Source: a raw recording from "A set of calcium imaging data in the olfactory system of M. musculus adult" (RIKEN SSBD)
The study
Two-photon GCaMP imaging in living adult mice of olfactory sensory neurons and of mitral/tufted cell dendrites in olfactory bulb glomeruli, under controlled nasal airflow. Series vary airflow rate, odor, dilution, and periodic versus continuous airflow.

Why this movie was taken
It is one trial of many, in a tracheotomized mouse with artificial sniffing (one cycle per 0.6 s, inferred). Signal is GCaMP3 in mitral/tufted cells (dendrites in glomeruli, inferred). Odor: ethyl hexanoate 1:100 (inferred from file label), for 12 s; onset about 55 s is inferred from other signals in the series, not recorded. Both panels show the same 366 x 24 µm strip. Top: fluorescence (gray, lightly smoothed). Bottom: dF/F against the 48-53 s mean, with 4 µm blur: black no change, red +30%, yellow +80%, white +150% or more, blue -25%, cyan -50%. There are 276 frames, 0.101 s apart, each the mean of 3 scans, covering 48.0-75.8 s of an 81 s recording. Motion and bleaching are uncorrected, so tissue shifts can appear as dF/F changes; detector offset is not subtracted; strong responses can clip.

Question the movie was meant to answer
Does calcium in these dendrites change around odor exposure and with the sniff cycle, and if so where and when?

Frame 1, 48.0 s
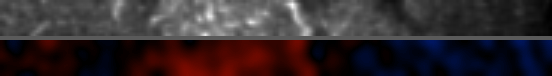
The strip crosses the glomerular layer of the olfactory bulb, where mitral and tufted cells send their apical dendrites into glomeruli to meet sensory axons. In mice, each glomerulus collects axons from sensory neurons sharing one odorant receptor. These axons release glutamate onto the dendritic tufts, while periglomerular interneurons inhibit both sides. Depolarization and spikes spreading into the tufts admit calcium, which GCaMP3 reports with a lag. Because the trachea is opened, breathing no longer drives nasal air; a pump draws it in about every 0.6 s, and in rats airflow without odor can already pace mitral/tufted firing, probably because the sensory neurons are pressure-sensitive (PMC3027679). Ethyl hexanoate, due near 55 s, will test which tufts its receptors drive and whether they follow each sniff.

Before odor, one dense, mottled patch of fine processes, probably a glomerular tuft, sits beside a thick, bright process that may be a dendrite near its edge. The calcium signal of both is already about 10% above its own 48–53 s mean, while the neuropil just beyond the process lies near its mean and the dimmest neuropil farther out a few percent below. The tuft is therefore probably fluctuating at rest, through airflow-driven or spontaneous input, although a single frame cannot separate this from a small tissue shift.

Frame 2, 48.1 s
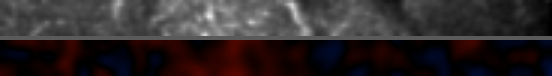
Calcium in the tuft is already draining from its resting excess: its signal falls from about 10% above the mean to about 5% within a tenth of a second, with the strongest patches left in its middle. The thick process falls with it, from about 10% to 3%, as expected if it is a dendrite sharing the tuft's input. The neuropil regions around them change by no more than about 3%.

The excess is measured against a mean rather than a silent baseline, so its halving does not require unusually fast calcium removal; a burst of input that has just ended could fade this way through GCaMP3's lag. The fine processes hold their positions to about 0.1 µm, which gives no support to a sideways tissue shift, although a small change of focus is still possible. Only a rise and fall repeating every 0.6 s in the same tuft would support sniff-driven input.

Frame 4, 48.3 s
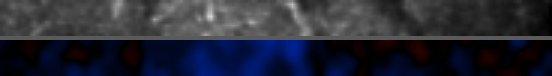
The glomerular tuft is now in the falling part of a resting calcium swing: its signal slides from about 5% above its mean, through the mean, to about 7% below it in 0.2 s. The thick process at its edge falls further, to about 11% below, while the neuropil on either side stays within a few percent of its own mean. The fine processes inside the tuft hold their positions as they dim, so sideways movement explains little of this; a small change of focus is still possible.

A steady fall confined to one tuft and its bordering process fits shared synaptic input fading across their dendrites. Probably airflow excited this glomerulus's sensory axons shortly before or around 48 s, and calcium is now being pumped out between sniffs. About 0.3 s of decline could be half a 0.6 s cycle, so a rebound over the next few tenths of a second would support this.

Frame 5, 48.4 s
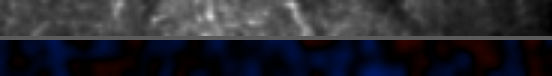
The glomerular tuft is coming out of its dip: across nearly its whole width, calcium signal returns from about 7% below its mean to about 2% below within 0.1 s, and the thick process recovers from about 11% to 4% below. The fine processes stay in place, and the neuropil on both sides remains within about 4% of its mean.

This is the rebound that a 0.6 s cycle would predict, with the low point about 0.3 s after the high one. If it is real, the next puff of pumped air is probably exciting this glomerulus's sensory axons, and their glutamate is depolarizing the tufts of many mitral and tufted cells together, reopening calcium entry. The signal has not yet passed its mean, however, so a slight change of focus could still produce the step. A climb above the mean by about 48.6 s would strengthen the sniff-locked reading; staying flat would weaken it.

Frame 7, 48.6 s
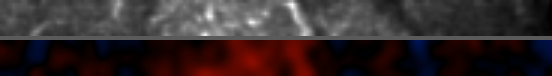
The glomerular tuft is filling with calcium again. Its signal climbs from about 2% below its mean to about 5% above by 48.5 s and 9% by 48.6 s, reaching about 14% in places; the half nearest the thick process is highest. That process rises to about 14% too, so it is probably a dendrite sharing this glomerulus's drive. Neuropil on both sides stays within about 4% of its mean, and the fine processes hold nearly the same positions.

The climb I set as a test has occurred, with high signal at 48.0 and 48.6 s, one sniff cycle apart. Probably pumped air is mechanically exciting this glomerulus's sensory axons before any odor. Their glutamate would depolarize mitral and tufted dendrites together, and the graded rise over 0.2 s fits calcium entry seen through GCaMP3's lag. One cycle is still thin evidence: the pump could also move the tissue at this period, though a focus change should disturb neighbouring neuropil as well.

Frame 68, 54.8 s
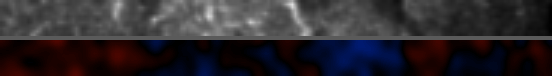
The glomerular tuft has kept cycling with the pumped air through the whole wait for odor, about ten more cycles with a period of 0.60 s and a swing of roughly 15%. In the last one its calcium bottoms about 9% below the mean at 54.3 s, passes the mean near 54.5 s, peaks about 8% above at 54.6 s and is back near it by 54.8 s. The thick process keeps exact step. The tissue shows no sideways movement locked to the cycle, and the far territory past the dark gap varies by only about 2% at this rhythm, so a pump-driven focus change shared by the whole field is unlikely, although a local one is not excluded. This strengthens the idea that pumped air, not odor, rhythmically drives this glomerulus's sensory axons.

Two neighbours follow the air too, but more weakly and later. The neuropil beyond the thick process swings by about 5–9%, roughly 0.1 s behind the tuft, and the neuropil on the tuft's other side by about 4%, roughly 0.15 s behind. Such lags fit separate glomeruli, each with its own airflow drive. The neuropil beyond the process slides from about 5% above its mean at 54.2 s to 6% below at 54.8 s; local inhibition could contribute. Nothing here yet requires ethyl hexanoate.

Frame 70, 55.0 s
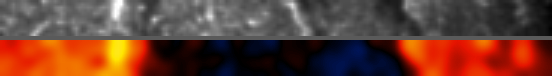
Ethyl hexanoate has probably reached the sensory neurons, and two glomerular territories flanking the middle of the strip are filling with calcium. The neuropil on the tuft's side away from the thick process jumps from about 4% above its mean to 26% at 54.9 s, then 43% at 55.0 s; a bright process within it, perhaps a dendrite, reaches about 75%. The territory past the dark gap rises to only about 9% at 54.9 s, then to about 30%, and 40–50% at its edge, so it lags by about 0.1 s. Its receptor may bind the odor more weakly, or its sensory neurons may meet it later.

Both rises stop at sharp borders while fine processes stay in place, which fits separate glomeruli, each driven by its own receptor's axons, and argues against tissue movement. The tuft between them dips to about 6% below its mean at 54.9 s and returns to it by 55.0 s, continuing its 0.6 s cycle. The neuropil beyond the thick process stays 5–8% low, so neither yet shows odor excitation.

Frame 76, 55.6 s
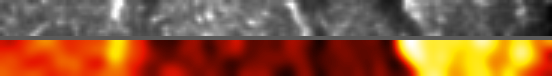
Ethyl hexanoate now drives the four territories on different time courses. The first responder follows the sniff: its calcium crests near 44% at 55.0–55.1 s, falls to 16% by 55.4 s and is back at 40% by 55.6 s, so its sensory axons probably fire in a brief burst per inhalation and calcium clears between bursts. The territory past the dark gap instead climbs to about 80% by 55.3 s, higher at its edge, dips only to about 74% at 55.4 s and reaches 85% by 55.6 s. It therefore carries a small sniff step on top of a large sustained load, suggesting longer-lasting input or calcium entry that outpaces removal. My suggestion that its lag meant weaker odor binding now looks unlikely.

The cycling tuft peaks at 55.3 s, close to its resting schedule, at about 32%, more than three times its resting crest. It then falls only to about 14%, so its rhythm is riding on a raised calcium level and odor is probably adding steady drive to the airflow drive. The neuropil beyond the thick process stays slightly low until 55.2 s, then rises to 19% by 55.4 s; weak late excitation or release from inhibition could explain this. Fine processes hold their positions, so the staggered timing is hard to attribute to movement.

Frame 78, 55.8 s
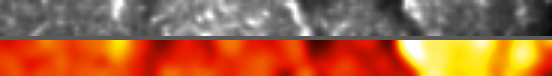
The second odor-laden sniff is now exciting the cycling tuft and, more weakly, the neuropil beyond the thick process. The tuft's calcium climbs from about 16% above its mean at 55.6 s to 29% at 55.7 s and 36% at 55.8 s, and the thick process rises with it, as expected if its dendrite shares this glomerulus's axons. The neuropil follows more slowly, from 14% to 28%. A second rise one cycle after its first makes repeated weak excitation more likely, though rhythmic release from inhibition remains possible.

The first responder already crests at 48% at 55.7 s and eases to about 41% by 55.8 s, while the tuft is still filling. The same order appeared last sniff, so each glomerulus probably has its own phase, set by when its sensory neurons reach firing threshold and by local inhibition. The territory past the dark gap crests near 93% at 55.7 s, close behind the first responder; its second burst adds to calcium that was hardly cleared after the first.

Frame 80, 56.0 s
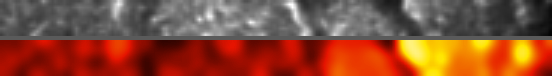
The neuropil beyond the thick process is now clearly excited, and late in the sniff: its calcium climbs from 28% above its mean at 55.8 s to 40% at 55.9 s and holds near 38% at 56.0 s, while the neighbouring tuft falls from 36% to 19%. This is about twice its previous-sniff level and fills a sharply bordered patch, so it probably belongs to another glomerulus whose sensory axons are recruited slowly as odor accumulates. Early local inhibition could add to the delay, but release from inhibition alone now seems less likely to produce so large a rise.

The first responder also drops, from about 41% to 20%, as calcium clears between bursts. The territory past the dark gap falls from about 91% to 61%, a far deeper sniff trough than its first, so its drive is already losing the sustained part and follows the sniff more openly. Opposite changes in neighbours, with processes in place, argue against a shared focus shift.

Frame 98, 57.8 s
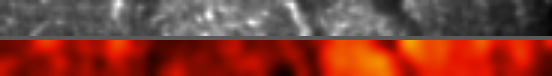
Three sniffs later, at about the same phase, the odor response has redistributed rather than simply grown. The late-excited glomerulus beyond the thick process has built up from about 38% to 45–50% above its mean. It keeps about 39% even at its low point near 57.4 s, so each sniff probably adds calcium before the last load is cleared.

The territory past the dark gap has weakened from about 61% to 33%. Its crests shrink from sniff to sniff, from about 93% through 77% and 65% to 57% at 57.5 s, while it still swings by roughly 20–25% with each sniff. The loss is therefore mainly of the sustained load on which the bursts ride. Adaptation of its sensory neurons, or inhibition of their terminals by periglomerular cells, could cut the drive; bleaching should not spare its neighbour.

The first responder still peaks near 47% at 57.5 s and the cycling tuft near 34% at 57.6 s, while the late glomerulus peaks as both fall. This repeating order, with the tuft about 0.1 s and the late glomerulus about 0.25 s behind the first responder, supports a separate sniff phase for each glomerulus.

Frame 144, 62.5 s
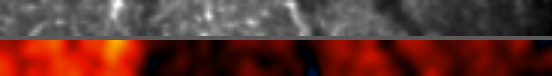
Over the next 4.7 s of odor, the glomeruli adapt unequally. The first responder holds its burst, still swinging from 19% at 62.0 s to 47% at 62.2 s, and its bright process to about 63%, so inhaled ethyl hexanoate and GCaMP3 signal are both holding up there.

The territory past the dark gap has lost its sustained load, decaying with a time constant of about 2 s; it now nears baseline between sniffs and crests at only about 15%. The late glomerulus has lost about half of its build-up: it sat near 30–35% around 59–60 s with little rhythm, and now reaches 27% at 61.9 s, 12% at 62.3 s and 24% at 62.5 s, low when the first responder is high. The cycling tuft has sunk from crests above 30% back to a swing between about 5% below and 9% above its mean, much as before odor, so its odor-driven addition has faded.

Such selective loss argues against odor depletion or uniform bleaching. Receptor-specific adaptation of sensory neurons, or presynaptic and lateral inhibition by periglomerular circuits, probably weakens these inputs. In other mice, glomerular habituation to a 30 s odor was traced mostly to the sensory neurons themselves (PMC4585128).

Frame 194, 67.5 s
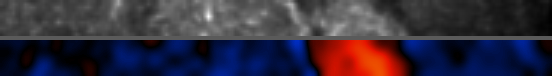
Ethyl hexanoate has probably just left the nose, while pumped air continues. The first responder gives its last burst at 66.5 s, about the twentieth, still reaching about 42%; its calcium then drains to 7% by 66.9 s and to its mean by 67.1 s. The burst due near 67.1 s never comes, so its sensory axons have lost their odor drive. The territory past the dark gap kept cresting at about 15% with every sniff to the end and then also stops, settling about 5% below its mean; residual inhibition could explain the dip. The cycling tuft still rises from 7–9% below its mean to about 9% above at 67.1–67.2 s, then falls. This rhythm, kept on its pre-odor schedule, strengthens the case for mechanical excitation by airflow.

The late glomerulus alone stays excited. During the odor it wandered irregularly between about 7% and 34%; as its neighbours fall silent it climbs from 24% to 36% at 67.3 s and is still near 31%. Slowly clearing odor may still excite its receptors, or it may be released from lateral inhibition as neighbours quieten. Its earlier weakening was therefore not a lasting loss of responsiveness.

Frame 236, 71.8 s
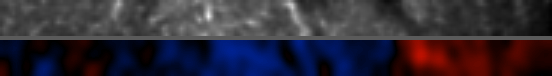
The late glomerulus has stopped responding after outlasting the odor by about 2 s. Its calcium peaks again near 36% at 67.8 s, halves by about 68.9 s, crosses its mean at 69.4 s, sinks to about 14% below it at 70.2 s and sits about 5% below now. Slow clearance of ethyl hexanoate from its receptors fits such a drawn-out tail. In other mice, glutamate input to some glomeruli likewise returns slowly to baseline after odor (PMC8059884). The undershoot may reflect loss of resting drive, inhibition or bleaching.

The territory past the dark gap moves the other way, from about 5% below its mean to about 13% above, starting near 70 s and strongest beside the gap. Bleaching would not produce a rise, and the tissue's sideways position barely changes over these seconds. The pattern of the rise inside the territory resembles its earlier odor response, so delayed excitation or rebound from inhibition is likely, though a slow focus change could contribute.

The cycling tuft still swings near its old schedule, from about 15% below its mean to near it. Airflow drive thus seems to persist on a lowered baseline, perhaps from residual inhibition or bleaching. The first responder sits near its mean, so any bleaching is not uniform.

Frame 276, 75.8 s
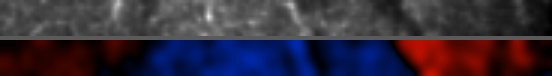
Without odor, the cycling tuft continues to follow the pumped air: its calcium lies 12–13% below the mean at 75.2–75.3 s, rises to the mean at 75.5 s, and is back to about 11% below by 75.8 s. This peak falls within a frame or so of the pre-odor schedule, so airflow probably still excites its sensory axons rhythmically. Swings are somewhat smaller, about 11–12%, and on a lower baseline, through residual inhibition, adaptation or bleaching.

The late glomerulus stays 5–16% below its mean with little rhythm, and the first responder hovers from its mean to about 6% above, so neither retains clear odor drive.

The territory past the dark gap is still raised, by about 4–16%, and up to 25% in spots beside the gap. It has also gained a weak rhythm at the sniff period, of about 3–6%, cresting roughly 0.2–0.3 s after the tuft; before odor it hardly varied. Its brightening repeats the pattern of its odor response more closely than that of its resting brightness, so prolonged or rebound calcium in these dendrites now seems more likely than slow tissue drift, although a focus change cannot be excluded.

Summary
Mitral and tufted cell dendrites gather input from sensory axons in glomeruli; calcium entering during excitation brightens GCaMP3. Four territories, probably separate glomeruli, behaved differently. Before odor, the cycling tuft already swung by about 15% (roughly 8% either side of its mean) with every 0.6 s of airflow, probably because pumped air excites its sensory axons mechanically; two neighbours followed more weakly and later, and the territory past the dark gap hardly at all. At 54.9–55.0 s, two flanking territories filled with calcium. The first responder then fired 20 bursts, one per sniff, swinging between about 17% and 45% until its last crest at 66.5 s. The territory past the dark gap climbed to about 80% by 55.3 s and 93% by 55.7 s, then lost this sustained load with a time constant near 2 s, leaving sniff crests of about 15% until the odor ended. The cycling tuft was lifted to crests of 32–36%, with its swing only modestly larger, and sank back to its resting range by 62 s. The late glomerulus built up over successive sniffs to about 50% by 57.7 s, often nearly opposite in phase to the first responder, then wandered between about 7% and 34%, rose again to about 36% as the odor ended, and drained by 69.4 s. Afterwards only the tuft kept a strong airflow rhythm, while the territory past the dark gap brightened slowly by about 10%.

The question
Yes: calcium changes both with odor and with the sniff cycle, in patterns specific to each territory. The answer is clear for the first responder: it swings by only about 4% before 54.9 s, by about 25–30% on every sniff until 66.5 s, and weakly again afterwards. The large, sharply bordered rises at 54.9–55.6 s, with processes in place, exclude simple movement. The tuft's rhythm runs through the whole movie with no sideways movement locked to it, while the territory past the dark gap stays nearly flat before odor, so airflow drive is likely, although a local pump-locked focus change is not excluded. Odor timing is inferred and this is one trial. The tissue slides by about 0.7 µm during the odor, too little and too slow to make the bursts. The slow rise past the dark gap after 70 s looks like calcium in the dendrites that answered the odor, but a focus change could contribute.

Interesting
1. The first responder keeps its burst size for 20 sniffs, while the territory past the dark gap loses its sustained load within seconds but keeps small bursts. The difference is well supported; the cause is a guess. In other mice, habituation to prolonged odor was traced mostly to the sensory neurons (PMC4585128), and adapting or facilitating patterns were already present in the glutamate input (PMC8059884), so receptor-specific adaptation is the simpler guess over presynaptic inhibition. Imaging sensory terminals while blocking GABA-B receptors, across dilutions, would separate them.

2. The late glomerulus peaks as the first responder falls, builds up, fluctuates, and rises again just as its neighbours fall silent. Weak receptor binding with slow clearance, or release from lateral inhibition, could explain this. I am fairly sure of the timing in this trial, though its rhythm is weak after 57.6 s, but not of the mechanism. Repeated trials, faster imaging and silencing periglomerular cells would test it.

3. Odor lifts the cycling tuft's calcium for about 6 s but barely changes the phase of its airflow rhythm. In the first responder, odor turns a weak rhythm that trails the tuft by about 0.15 s into strong bursts that lead it by about 0.1 s. Mechanical and odor signals may therefore converge on the same glomeruli, with odor advancing the timing of strongly driven ones. I am moderately sure. Stopping airflow, varying its rate, and imaging a calcium-insensitive label would test this and expose movement and bleaching.

